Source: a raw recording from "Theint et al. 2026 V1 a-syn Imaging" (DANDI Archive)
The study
The authors inject primary visual cortex (V1) of Thy1-jRGECO1a mice with alpha-synuclein pre-formed fibrils, which seed aggregates, or a control solution. They image awake mice through a cranial window over the following months to ask how cortical alpha-synuclein pathology affects spontaneous and visually evoked activity.

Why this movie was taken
It is one of many recordings in the collection, not selected for its content. Awake, head-fixed mouse 329, 5 months after injection; fibril or control is not stated. Plane: upper layers of V1, 36 µm deep. jRGECO1a brightens when neurons and their processes fire; it does not report aggregates. Left: fluorescence. Right: rise above each pixel's 30th percentile (dF/F, black 0%, white +60%), smoothed, with photon-noise grain. By protocol, gratings in one of 8 directions were shown to the opposite eye for 1 s, with 3 s gray between; onsets and directions are not in the file. Excerpt of 59.6 s, 150 frames, 0.4 s apart, each averaging four raw 10 Hz frames. Pixels 1.1 µm. Frames were aligned in-plane; depth motion and bleaching are uncorrected. Structures are unlabelled.

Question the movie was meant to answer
What activity, if any, occurs in this V1 field while the mouse views drifting gratings?

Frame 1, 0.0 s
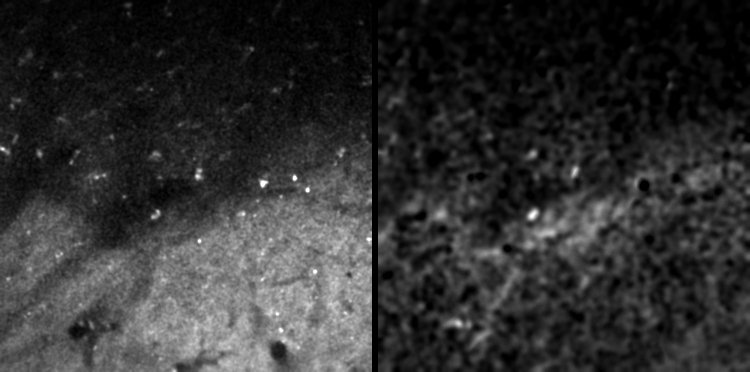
The tissue is probably the very top of visual cortex, cut obliquely where the brain surface curves or tilts under the window. The bright, finely grained side fits layer 1 neuropil: apical dendrite tufts of deeper pyramidal cells, with axons that contact them, packed too densely to separate. No neuronal cell bodies stand out, as expected this shallow. The dim side is probably pia and overlying meninges, where scattered bright specks may be autofluorescent cells; dark bands and holes in the neuropil are likely blood vessels or their shadows.

When these neurons fire, calcium enters through voltage-gated channels, and in dendrites also through synaptic NMDA receptors, and jRGECO1a brightens. In V1 generally, drifting gratings drive direction- and orientation-selective cells, while running and arousal shift activity more broadly. The experiment asks whether such signals are present here, and, across animals, whether synuclein pathology alters them.

At this moment the neuropil is already raised as a sheet, by roughly 10% in its interior and more along its border with the dim tissue. That could be weak calcium entry shared by many tufts and axons; a faint thin streak may be a dendrite or a vessel edge. The extra lift at the border is less secure, because a small depth change would alter brightness most there. Compact bright spots beside dark ones need only a sub-micron sideways shift.

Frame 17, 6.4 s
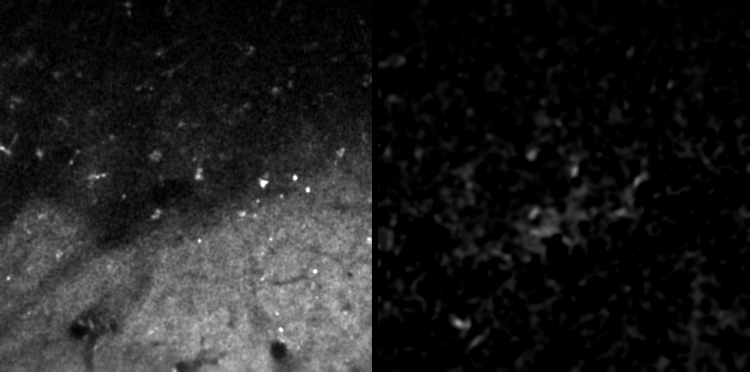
The layer 1 neuropil rises and falls as a sheet, with no single dendrite or cell clearly firing. The signal present at the start drains away by about 2.4 s. The interior then climbs some 12% to a peak at 3.2 s, stays almost as high at 3.6 s and is largely down by 4.4 s, gives a weaker rise at 4.8 to 5.2 s and is back at its floor by 6.4 s. Other work finds that Thy1-jRGECO1a cell signals fall by half in 0.11 to 0.18 s (PMC6181368), so rises lasting a second reflect activity spread over that time, not one synchronous burst.

The dim meningeal-side tissue behaves differently: it lifts sharply at 3.2 s and has lost most of that by 3.6 s, while the neuropil is still high. That is what brief stray light from the screen would do as a grating appears, so the longer neuropil rise is a candidate visual response. The weaker one near 5 s has no such sharp partner and may be spontaneous.

The border also fades slowly throughout, from about 20% to a few percent above baseline, as a slow depth drift would cause. Its persistent patch need not be firing.

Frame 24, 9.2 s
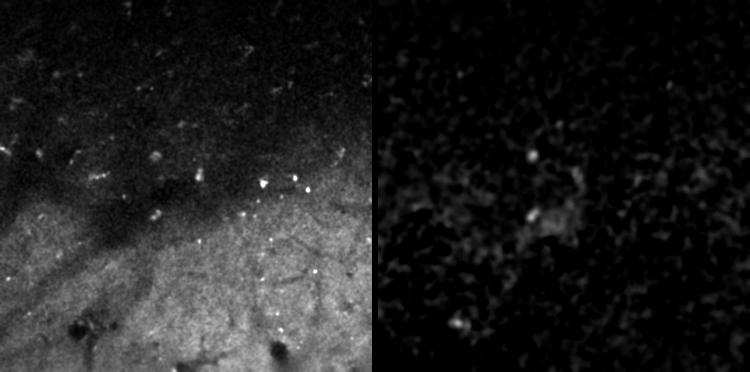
The layer 1 neuropil gives a weaker rise at 7.2 s, about 4% above its level just before, still partly up at 7.6 s and back at its floor by 8.8 to 9.2 s. The dim tissue lifts more than this in proportion at 7.2 s and is down again by 7.6 s, as stray screen light would make it. Coming 4.0 s after the similar flash of light at 3.2 s, it fits the next grating. Part of the neuropil's own rise must then be light, leaving only about 2% as a possible visual response of tufts and axons, smaller than after the previous flash.

Below the border, two small neuropil patches brighten in turn, each faint and lasting about two frames around 8.0 to 8.8 s. They could be local dendritic or axonal calcium signals, but barely exceed the grain.

The capillary-like branches do not change in contrast beyond the noise, so nothing here shows a fast move in depth. The border patch and compact spots stay raised while the sheet dims, which fits the slow drift already seen at this oblique edge. One spot is a small rounded body in the dim tissue, probably a meningeal or perivascular cell.

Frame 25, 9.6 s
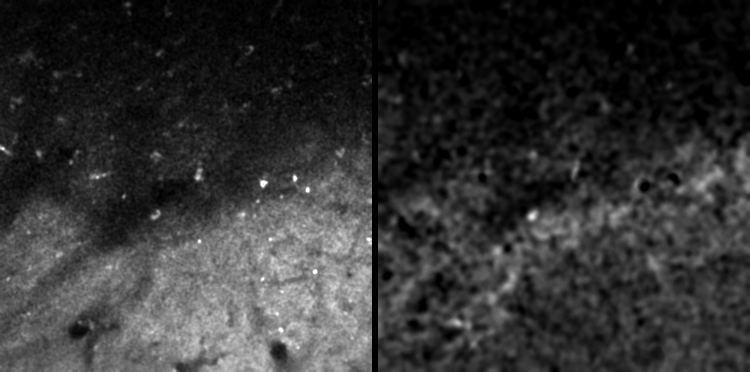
The layer 1 neuropil brightens abruptly within 0.4 s, by about 12% through its interior and slightly more along the border, one of the clearer signs so far of calcium entering many tufts and axons together. It comes 2.4 s after the last flash of screen light, off the 4 s grating schedule, and without a comparable sharp flash: the dim tissue gains only about 7% of its low baseline. That smaller lift could be neuropil fluorescence reaching the dim tissue from out of focus. Spontaneous or arousal-linked input is therefore a better explanation than a grating, though behaviour is not recorded here.

A fast depth shift is not supported. The capillary-like branches keep their contrast, and the rounded body in the dim tissue still stands out by about its usual amount. Bright specks at the border have dark or crescent-shaped partners, but a sideways slip of a fraction of a micron is enough to make these. Where neuropil meets meninges obliquely, small movement could still exaggerate the bright rim.

A faint oblique streak in the neuropil barely exceeds the grain and does not establish a single active dendrite.

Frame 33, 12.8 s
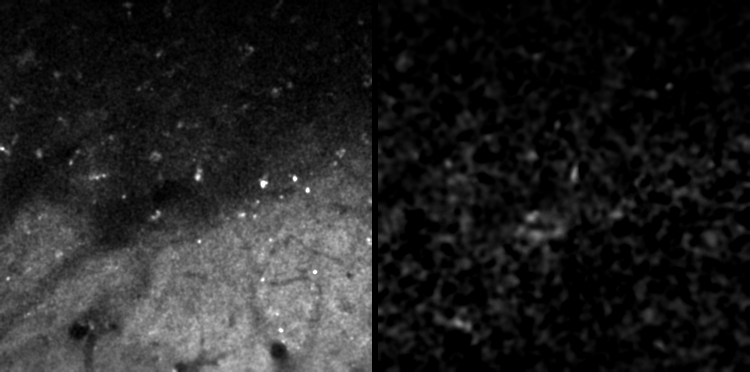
The layer 1 neuropil finishes one rise and makes another, and the second looks like a visual response. The 9.6 s rise is still strong in the interior at 10.0 s and has lost most of its height by 10.4 to 10.8 s. The interior then climbs to about 9% at 11.2 s, reaches its maximum near 12% at 11.6 s, holds at 12.0 s and is back near its floor by 12.8 s.

The dim tissue instead peaks sharply at 11.2 s and halves by 11.6 s, just as the neuropil is peaking. Stray screen light would act everywhere at once and stop with the stimulus; calcium in tufts and axons should lag and outlast it, as seen here. No individual dendrite or axon stands out, and the oblique streak did not persist.

The flashes in the dim tissue at 3.2, 7.2 and 11.2 s are exactly 4.0 s apart, the protocol's grating cycle, so they probably mark grating presentations. The 9.6 s rise falls between two of them and fits spontaneous or arousal-linked activity. The capillary-like branches keep their contrast throughout, giving no sign that the rises come from depth movement.

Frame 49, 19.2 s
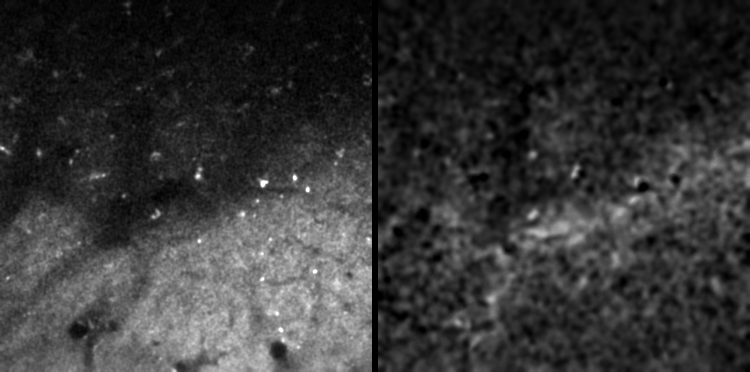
The layer 1 neuropil makes a small, early rise at 13.6 s and then two rises timed to the 4 s grating cycle. In the first of these the interior peaks at only about 6% at 15.6 s, stays up at 16.0 s and reaches its floor by 17.2 s. The dim tissue flashes at 14.8 to 15.2 s, so the neuropil peaks just after the screen light, which fits a weak visual response of tufts and axons.

The second is larger. The interior gains about 8% by 18.8 s and reaches 11% at 19.2 s, when the dim tissue gives its strongest flash so far. The meningeal-side lift is therefore better explained by stray screen light than by the tissue moving. Added light accounts for only about 2% of the interior's brightness, leaving most of its rise as a candidate calcium signal.

The border brightens most, and a bright line appears along a vessel-like dark band, as a slightly displaced edge would produce, so small movement may add to the rim. The capillary-like branches do not soften measurably. The flashes at 15.2 and 19.2 s extend the 4.0 s series to five.

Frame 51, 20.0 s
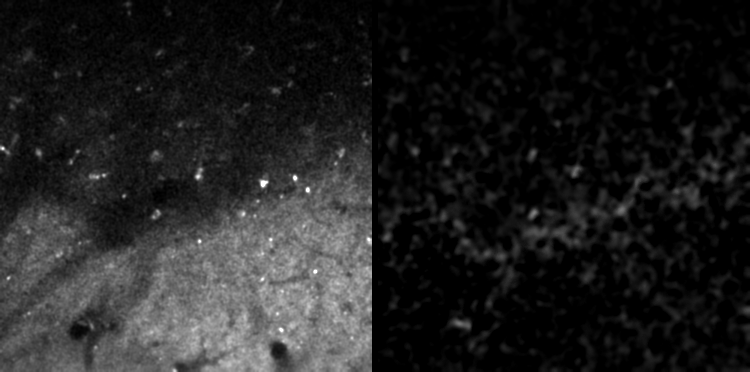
The layer 1 neuropil falls back to its floor within 0.8 s, as expected when a brief grating ends and calcium is cleared from tufts and axons. The interior is still about 7% up at 19.6 s and flat by 20.0 s. In other Thy1-jRGECO1a mice, signals in V1 cells fall by half in 0.11 to 0.18 s after a visual response (PMC6181368), so the indicator can easily follow a decline this quick.

The meningeal-side tissue darkens too, losing more than half its lift by 19.6 s and the rest by 20.0 s. This mainly reflects the screen light going out and needs no tissue displacement. The border loses its rise alongside the interior and keeps only faint remnants.

The capillary-like branches keep their contrast through the fall, apart from frame-to-frame noise, and the bright bodies keep their brightness, so the fall does not come from a visible change of depth. The dark partners beside border spots come and go with sub-micron sideways slips. No individual process shows the response on its own.

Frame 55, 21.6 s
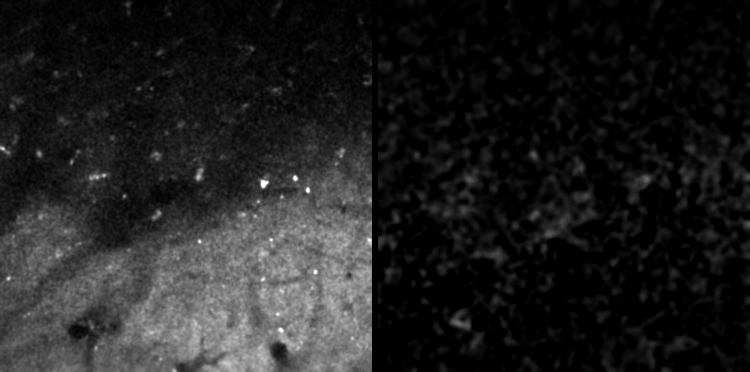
The layer 1 neuropil stays near its floor throughout, so these tufts and axons show no detectable shared calcium entry in the gray interval between gratings. The interior sits 2 to 3% below its baseline from 20.4 to 21.2 s, and the dim tissue is equally quiet, with no flash of screen light. The last remnants of the 19.2 s rise along the border are almost gone by 20.4 s.

What remains sits at edges. A small patch at the border persists from 20.8 to 21.6 s, at first with a sharp dark lower margin, as a slightly displaced tissue edge would give. A compact spot stays raised beside the large vessel-like hole in the neuropil throughout; a shift or small calibre change of the vessel would explain this better than sustained firing of one process. The border and the compact bodies continue to change gradually, which fits a slow drift in depth rather than fast jumps.

A lift of only 2 to 3% returns at 21.6 s, too small to count as activity by itself.

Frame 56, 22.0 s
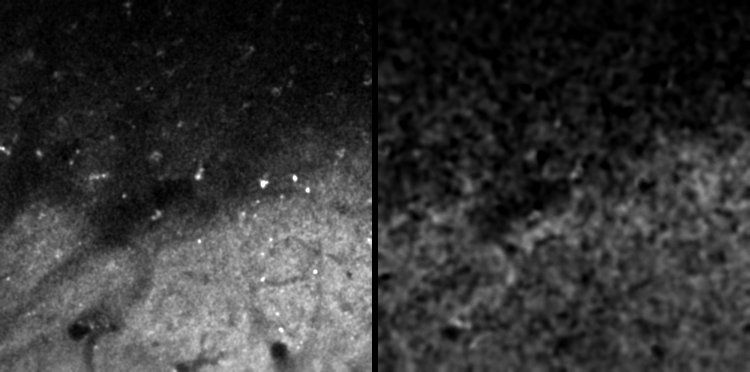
The layer 1 neuropil brightens by about 13% within 0.4 s, one of the clearest cases yet of calcium entering many tuft dendrites and axons together. The rise fills the interior almost evenly as well as the border, and a dark pocket beside the border stays dark. The far meningeal-side tissue lifts too, by about 7% of its low baseline, roughly half the proportion seen in the neuropil. Out-of-focus neuropil fluorescence, perhaps with a little stray light, could give that.

This rise comes 2.8 s after the last flash of screen light and 1.2 s before the next is due, so a grating is unlikely to have caused it. A spontaneous or arousal-linked volley into layer 1 fits better, and it shows that the sheet can be as active between gratings as during them.

The capillary-like branches keep their contrast, and most bright specks hold their places, which argues against a depth shift as the main cause. A bright arc along a curved vessel-like band still suggests a slightly displaced edge. No single process stands out.

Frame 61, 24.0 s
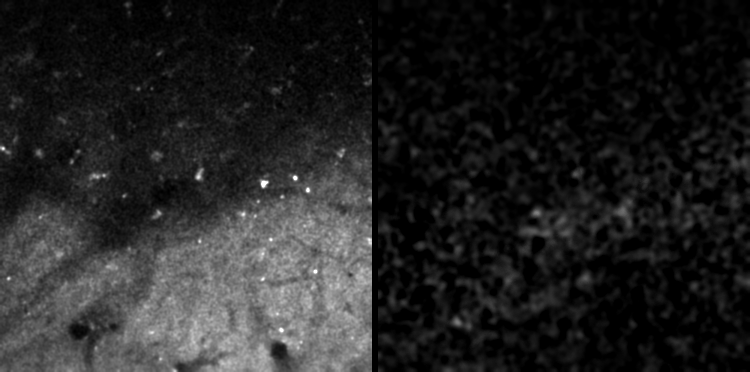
The layer 1 neuropil stays raised for about 1.6 s before falling, because a second input arrives before the 22.0 s rise has cleared. The interior is still 10% up at 22.4 s and 8% at 22.8 s, climbs again to about 11% at 23.2 s, and drops from 9% at 23.6 s to near its floor at 24.0 s.

The dim tissue is lifting by 22.8 s and flashes strongly at 23.2 s, 4.0 s after the 19.2 s flash, so a grating probably came on over the tail of the earlier, off-schedule activity. About 2% of the second peak is stray screen light. Because the neuropil was already active, the grating adds little further calcium signal here, and whether that reflects a weak response or overlap with the falling earlier rise cannot be told.

A patch of neuropil just below the border is brightest from 22.8 to 23.6 s and weaker, but still visible, at 24.0 s. A neighbouring bright spot becomes a crescent around a dark core at 22.8 s, which needs only a slight sideways slip. The patch may be a local response or an effect of the oblique edge.

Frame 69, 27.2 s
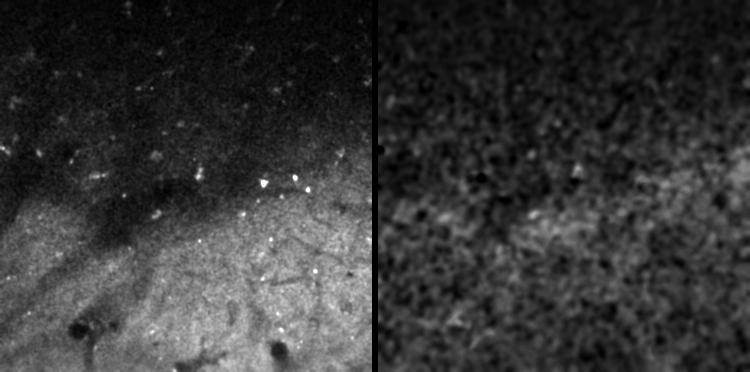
The layer 1 neuropil makes two shared rises, one between gratings and one with a grating. From its floor at 24.4 s the interior lifts by 25.6 s, reaches about 8% at 26.0 s and sinks to 3% by 26.8 s. This rise has no sharp flash of screen light at its peak and falls 2.8 s after the last one, so spontaneous or arousal-linked input is more likely than vision.

The patch just below the border rises earlier and far more, by about 20% at 26.0 s. Over the same period the bright specks and border briefly return part of the way toward their earlier appearance, and the tissue slips sideways by a fraction of a micron at 25.2 and 26.0 s. Some of the patch is therefore probably movement, perhaps the brain shifting as the animal stirs, over weaker activity in the interior.

At 27.2 s the interior refills evenly by about 9%, and the far meningeal-side tissue gives a strong flash. That is exactly 4.0 s after the 23.2 s flash, so stray screen light from a grating explains the dim tissue's lift and only about 2% of the neuropil's.

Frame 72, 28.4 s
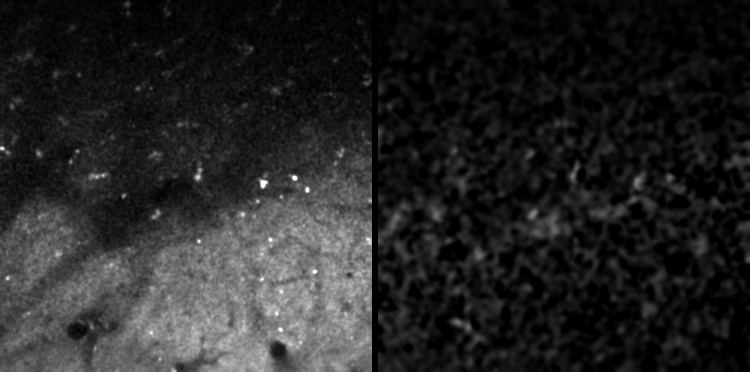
The layer 1 neuropil peaks 0.4 s after the flash of screen light and then falls, the order expected of a grating-driven calcium signal in tufts and axons. The interior reaches its highest level, about 15%, at 27.6 s, when the far meningeal-side tissue has already lost nearly half of its lift. Stray light alone would make both fall together. The interior then loses more than half its rise by 28.0 s and is near its floor by 28.4 s, a decline easily fast enough for calcium clearance after the stimulus.

The capillary-like branches keep their contrast during the peak and the fall, so a change of depth is not needed to explain either. At 28.4 s the tissue does slip sideways by roughly half a micron: a spot in the dim tissue narrows to a streak beside a dark partner, and new compact spots appear at the border. The slip accompanies the end of the fall, not its start.

The patch just below the border again outlasts the interior, and no single process stands out as firing.

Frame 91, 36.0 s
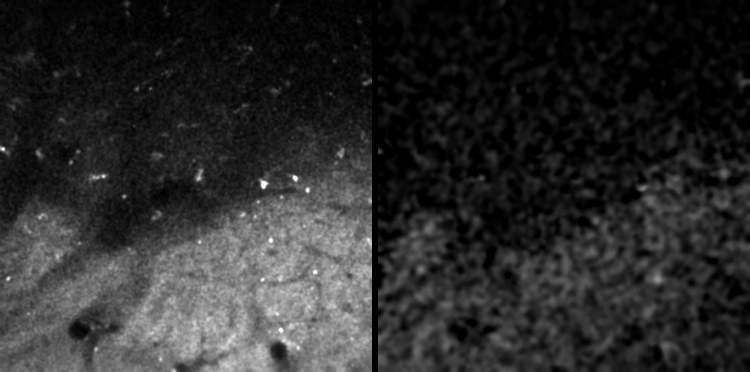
The layer 1 neuropil makes two rises with the grating cycle and at least one between them. After a small lift at 29.2 to 29.6 s, the interior climbs to about 12% at 30.8 to 31.2 s and eases to 3 to 4% at 32.0 s. A second rise of about 10% at 32.4 to 33.2 s has no sharp flash in the dim tissue and comes between gratings, so it is probably spontaneous or arousal-linked.

A third rise starts at 34.4 to 34.8 s, peaks near 13% at 35.2 to 35.6 s and is already falling at 36.0 s. The dim tissue flashes sharply at 31.2 and 35.2 s, continuing the 4.0 s series, and is dark again by 35.6 s while the neuropil is at its height. That makes this third rise one of the clearer candidates for a visual response in tufts and axons.

Meanwhile the field is drifting slowly in depth. The neuropil edge retreats, the border patch fades away, and bodies on the dim side weaken as some neuropil specks change. This continues smoothly through rises and quiet spells, so it explains the missing patch but not the second-long swings of the interior.

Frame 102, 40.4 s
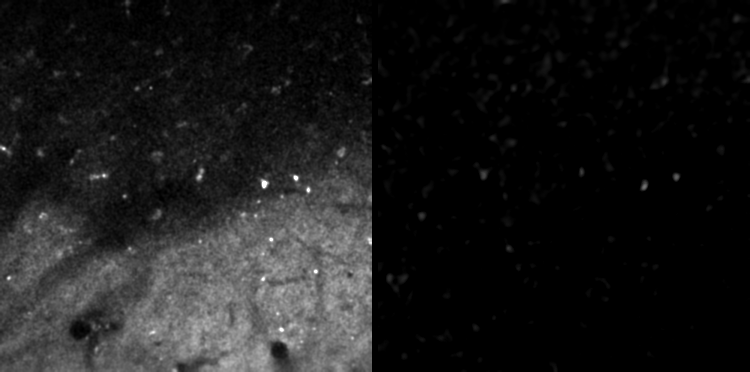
The layer 1 neuropil drops to its floor within 0.4 s, gives a weaker, uneven rise, then falls to its deepest level so far. The interior goes from 9% at 36.0 s to about -1% at 36.4 s, fast enough to be calcium clearance from tufts and axons once input stops. Signal returns at 38.4 s, most clearly in the neuropil lobe beyond the vessel-like dark band, dips at 38.8 s and rises to about 7% at 39.2 s.

The dim tissue flashes at 39.2 s, on the 4.0 s series, so this second step coincides with a grating. The neuropil hardly outlasts the light this time, which suggests one of the weaker visual responses. The 38.4 s step comes before the flash and may be spontaneous.

At 40.4 s nearly all the neuropil is some 7% below baseline, while the far dim tissue falls by about half as much. Lower ongoing activity could contribute. So does the slow depth drift, which has nearly run its course: it has left the border dimmer and makes several compact bodies look raised against their earlier state. Those bodies need not be firing.

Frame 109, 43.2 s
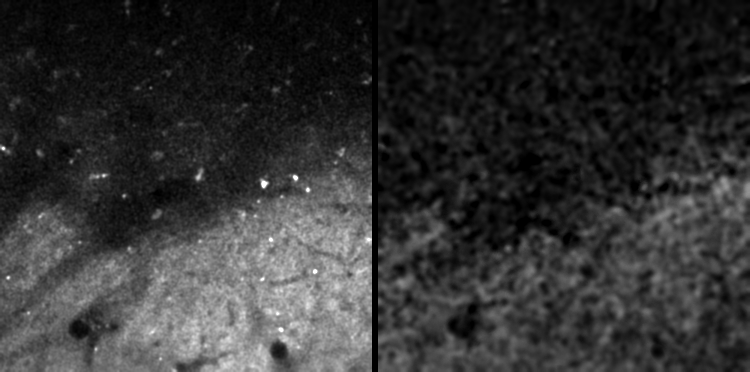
The layer 1 neuropil climbs out of its deepest trough, about 8% below baseline at 40.8 s, into a broad rise that begins before the next grating and peaks with it. The interior is still low at 42.0 s, reaches 5% at 42.4 s, 9% at 42.8 s and 13% at 43.2 s. The dim tissue barely changes at 42.4 s, starts to lift at 42.8 s and flashes at 43.2 s, on the 4.0 s series.

The early part therefore precedes the screen light by about 0.4 s or more. It could be spontaneous or arousal-linked calcium entry into tufts and axons, or anticipation of a regularly timed stimulus; one instance cannot tell. The last step adds a grating response to it, with about 2% from stray light.

The large vessel-like hole and a pocket beside the border stay dark, so a uniform proportional brightness increase does not fit. The border's strong lift comes with the flash. The capillary-like branches keep their contrast within the noise, and border spots gain dark partners as they would from a sub-micron slip, so fast depth movement is not needed.

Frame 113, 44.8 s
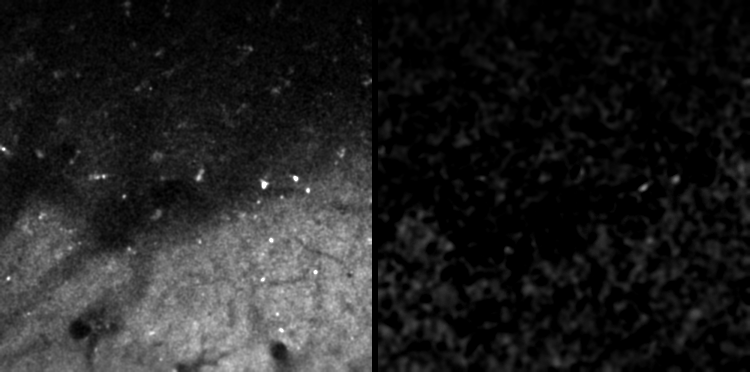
The layer 1 neuropil loses the 43.2 s rise in two phases: a quick drop as the grating's light goes out, then a slow decline of activity. The lift in the dim tissue mostly collapses by 43.6 s, as the screen light would. The interior loses nearly half of its rise in that step, too much for stray light alone, so calcium in tufts and axons is already falling.

What is left fades gradually, from about 7% at 43.6 s to 6% at 44.0 s, 5% at 44.4 s and 2% at 44.8 s. In other Thy1-jRGECO1a mice, signals in V1 cells halve within 0.11 to 0.18 s (PMC6181368), so this tail probably reflects continuing, tapering input rather than slow clearance of one burst. The capillary-like branches keep their contrast throughout.

Two compact border spots become prominent as the neuropil dims, one by 43.6 s with a dark partner and the second by 44.0 s. The tissue slips sideways by roughly half a micron at 43.6 s, and the spots lie on the edges of persistently bright bodies, so this displacement explains them better than firing. No single dendrite or axon stands out.

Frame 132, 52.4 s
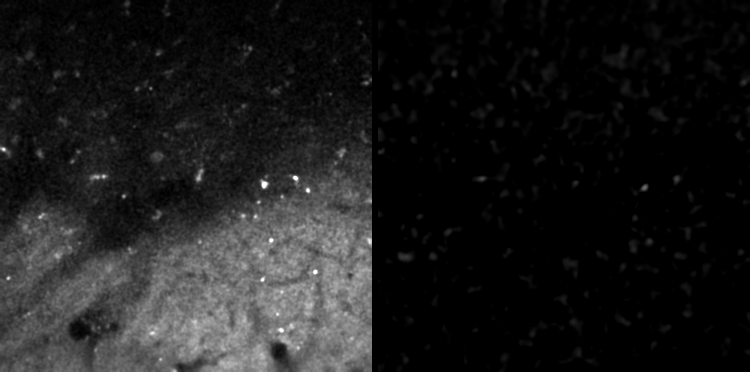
The layer 1 neuropil alternates between quiet and two grating-timed rises. From about 7% below baseline at 46.4 s, the interior gains some 12% to a peak at 47.2 s, stays up through 48.0 s and sinks again by 48.8 s. From another floor it gains about 5% at 51.2 s, is highest at 51.6 s and returns to its floor at 52.4 s.

In both, the dim tissue flashes for a single moment, at 47.2 and 51.2 s, rising 10 to 13% of its low baseline and proportionally more than the neuropil's height above its own baseline. That is the signature of stray screen light, now repeated every 4.0 s. The neuropil stays raised for 0.4 to 0.8 s after the light has largely gone, which fits calcium entering many tufts and axons in response to the grating. The responses differ in size, as they would if direction, arousal or both mattered, but direction is unknown.

The slow depth drift has levelled off. Compact border spots come and go with sideways slips of under a micron, and the capillary-like branches and large vessel-like holes stay as they were.

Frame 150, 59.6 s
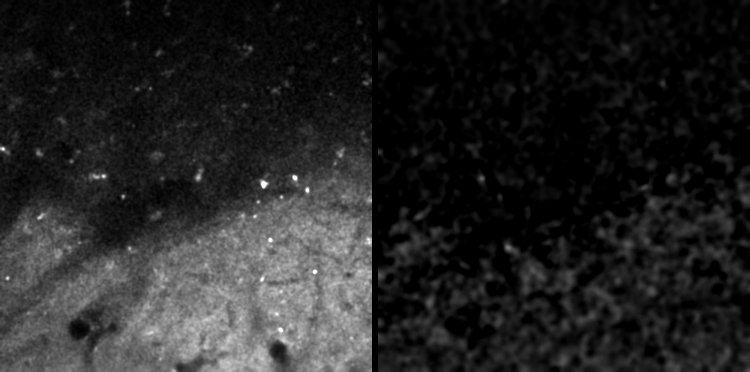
The layer 1 neuropil ends the recording with two more weak, shared rises that follow the gratings. It sits near its floor through 54.4 s, lifts by 54.8 s, and is highest at 55.6 to 56.0 s, about 11% above that floor. The dim tissue flashes at 55.2 s and has gone dark by 56.0 s, so the neuropil outlasts the screen light, as calcium entry into many tufts and axons would. The rise has gone by 56.4 to 56.8 s and the neuropil hovers near baseline through 58.8 s. At 59.2 s the dim tissue flashes once more, and at 59.6 s the neuropil is still climbing while that tissue has darkened.

The movie now holds 15 such flashes, every one 4.0 s after the last. On average the neuropil is 5 to 6% above its pre-flash level at the flash and 0.4 s later, after allowing for the added light, and it is raised 0.4 s after all 15. Rises between gratings, such as those at 9.6, 22.0 and 32.8 s, are as large.

Slight sideways slips persist, and the main capillary-like branches and large vessel holes are unchanged. Overall, this field probably carries weak visual responses spread through the neuropil, on top of spontaneous activity; no single process clearly fires.

